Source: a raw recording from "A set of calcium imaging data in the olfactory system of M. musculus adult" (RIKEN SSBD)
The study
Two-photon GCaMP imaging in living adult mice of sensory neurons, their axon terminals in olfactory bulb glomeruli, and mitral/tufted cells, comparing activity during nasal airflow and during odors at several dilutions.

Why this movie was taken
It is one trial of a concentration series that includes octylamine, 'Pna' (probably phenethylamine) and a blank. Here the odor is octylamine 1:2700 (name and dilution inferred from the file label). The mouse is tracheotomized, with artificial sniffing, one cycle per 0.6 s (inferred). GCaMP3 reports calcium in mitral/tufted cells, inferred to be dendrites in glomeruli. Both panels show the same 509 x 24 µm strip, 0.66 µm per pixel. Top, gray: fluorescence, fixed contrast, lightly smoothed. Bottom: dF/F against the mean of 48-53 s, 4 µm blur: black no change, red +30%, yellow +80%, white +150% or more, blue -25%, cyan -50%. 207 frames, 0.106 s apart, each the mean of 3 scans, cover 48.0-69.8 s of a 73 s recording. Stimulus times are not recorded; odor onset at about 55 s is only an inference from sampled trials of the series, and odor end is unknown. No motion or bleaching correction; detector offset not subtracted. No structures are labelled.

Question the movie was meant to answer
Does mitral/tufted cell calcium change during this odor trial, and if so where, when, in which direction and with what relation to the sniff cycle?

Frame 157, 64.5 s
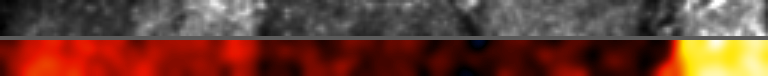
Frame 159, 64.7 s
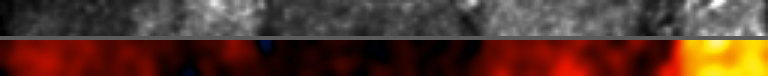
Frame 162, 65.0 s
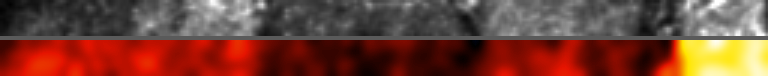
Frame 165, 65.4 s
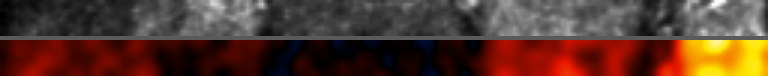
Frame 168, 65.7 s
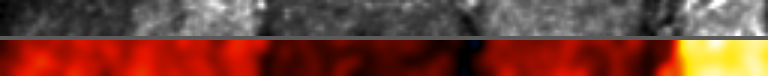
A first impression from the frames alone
Sniff rhythm of the large territory shifts from nearly in step to nearly opposite phase. Frames: before odor this territory lags the brightest one by only about 0.05 s. After its rhythm has disappeared during the odor, it returns with highs near 65.4, 66.0, 66.5, 67.2, 67.8 and 69.1 s, between the neighbours' peaks. It repeatedly rises while four territories fall and falls while they rise, with swings of about 5%. Some rises begin while the neighbours are still near their peaks, and some declines begin as the neighbours only start to rise. Established: sniff phase of mitral/tufted firing can carry odor information, and inhibition can delay it. Inference: puff-locked inhibition may now dominate the early phase, or a later odor input may have replaced the airflow input.

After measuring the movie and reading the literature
One territory's sniff rhythm nearly reverses after octylamine
In both octylamine trials from one mouse, a patch of the olfactory bulb whose calcium had pulsed nearly in step with its neighbours came back pulsing almost opposite to them, which it did not do in one blank trial or two trials with another odor; the cause is untested.

What cannot be tested comes first: no airflow trace, odor end, spikes or manipulation is available, so the cause of this change is open.

What is seen is firm for its size. Mitral and tufted dendrites in this strip pulse with the artificial sniff, every 0.6 s. Before odor the large territory right of centre pulses 37 degrees (0.06 s) behind the brightest one. During octylamine 1:2700 its pulse falls from 6.9% to about 0.5%. After 62 s the territory brightens slowly and the pulse returns, about 168 degrees behind its neighbour at 64.5-69.9 s; frame-to-frame correlation with that neighbour goes from +0.73 to -0.66. The same occurs in the other octylamine trial, 1:300 (58 to 154 degrees), and not in one blank (0 to -1) or two Pna trials (6 to -1, -4 to 9). So: 2 of 2 octylamine trials, 0 of 3 others, in one mouse.

Three measurements narrow it. On a fixed clock the territory itself moves 113 and 106 degrees, short of a true half-cycle. The change is gradual, and the first returning peaks trail the neighbours by only 0.1 s. And phase change is not special to octylamine: the right-end territory shifts by about 165-170 degrees in both Pna trials, though weakly.

An image artefact is unlikely. In 18 of 20 columns the late lag is 150-207 degrees, sniff-rate image shift is below 0.04 pixel, and the dark gap does not follow. Sharpness of the territory shows no sniff rhythm after odor, though focus has only this proxy. Frame averaging acts alike on all territories.

Two explanations stand about level. Each puff may suppress a territory that is now tonically active: during odor, a faint rhythm lies near the inverse of its own earlier one in both trials. Or late-arriving drive may have replaced the airflow response: the final shift is delay-like, and the strong rhythm grows with the slow brightening. Slow indicator clearance alone adds too little. Cycle shape does not separate rise from dip. Both of the first reader's inferences therefore remain possible. Low pre-odor pulses in octylamine trials warn of residual odor or trial order.

The nearest paper opened is PMC3432043, where 4 of 6 rat cells with upward respiratory oscillations turned downward in odor. Inverted after-odor responses are known in mouse glomeruli. What is left is a whole territory doing so late in the trial, with one odor and not another. The likely source paper could not be opened and may plot it.

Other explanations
(a) Later excitation: lingering or weak octylamine drives this territory later in each cycle in place of airflow input (about 0.40). For: the final shift (106-113 deg, about 0.18 s) is a delay of plausible size, and the strong rhythm appears along with the tonic rise (1:300: amplitude 1.6% at level 0.98, 5.3% at 1.10, 9.5% at 1.42). Against: the weak near-inverted rhythm before the rise.
(b) Slower calcium clearance alone: one-pole filtering adds at most about 44 deg for tau >=0.1 s, less than 106-113 deg; it could contribute to (a). Alone about 0.03.
(c) Motion, focus, crosstalk: about 0.05. Motion and crosstalk tested and against; focus only by proxy.
(d) Sniff-locked blood absorption: about 0.03; untested directly, but confined to one territory and absent in the blank.
(e) Unmasking of a standing opposite-phase population when the in-phase one is silenced (about 0.09). Opposite-like timing is ordinary here: R is at -133 deg to B in the blank.
Confound for all: in octylamine trials the pre-odor amplitude of Lg is already low (3.8-6.9% against 10% in the blank) and R's pre-odor phase already differs, suggesting residual odor or trial order.

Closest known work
NEAREST: PMC3432043 (opened): in rat M/T cells, 4 of 6 with upward respiration-locked membrane oscillation switched to a downward one during odor, attributed to a balance shifted to inhibition. Same: odor reverses the respiratory rhythm of output cells. Differs: single cells, voltage, rat, during odor. Left as new: a whole imaged territory, lasting at least about 5 s late in the recording, with one odor and not another (2 of 2 against 0 of 3 trials).
PMC13066794 (opened): mouse glomerular responses after odor are inverted relative to those during odor and persist for seconds; sniff phase not seen in the passages read.
PMC7378796 (opened): odor-evoked phase advance in putative mitral cells; cites Iwata 2017. Differs: advance, not delay or reversal.
PMC6597857 (opened): inhalation-linked suppression in GCaMP6f, also to clean air. Differs: no change of sign in the same unit in the passages read.
PMC5179112 (opened): respiration-driven inhibition shifts M/T activity across the cycle. Differs: optogenetic input.
PMC8059884 (opened): M/T suppression mostly mirrors reduced glutamate drive, a caution against assuming inhibition.
PMC3610170 (opened): glomerular sniff-response modelling; no reversal in the passages read.

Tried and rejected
Rejected: motion, gap crosstalk, detrending, display gamma, off-frequency noise, indicator lag alone.
Withdrawn after checking: my first statement that at 1:300 the full reversal precedes the tonic rise. Before the rise the rhythm is weak (1.6%) and about 265 deg behind B, a quarter cycle away from opposite; the near-opposite lag to B appears as the level climbs (231 deg at level 1.10, 204 at 1.42, 171 at 1.91). Also withdrawn: the vector subtraction as evidence for suppression.
PROCESSING: averaging 3 scans (0.106 s, about 5.7 samples per sniff) and smoothing act alike on all territories and cannot give one of them a different phase in only the octylamine trials; they do blur the cycle shape, so a dip cannot be told from a delayed rise. Aliasing of a heartbeat near 7.8 Hz to 1.67 Hz was not tested in unaveraged scans, but would have to match the sniff rate and affect one territory. The excerpt ends at 69.8 s, so how long the state lasts is unknown. The gray panel was used, so dF/F normalisation plays no part.
Not testable: airflow phase, odor end, trial order, cell type, same-dilution repeats.

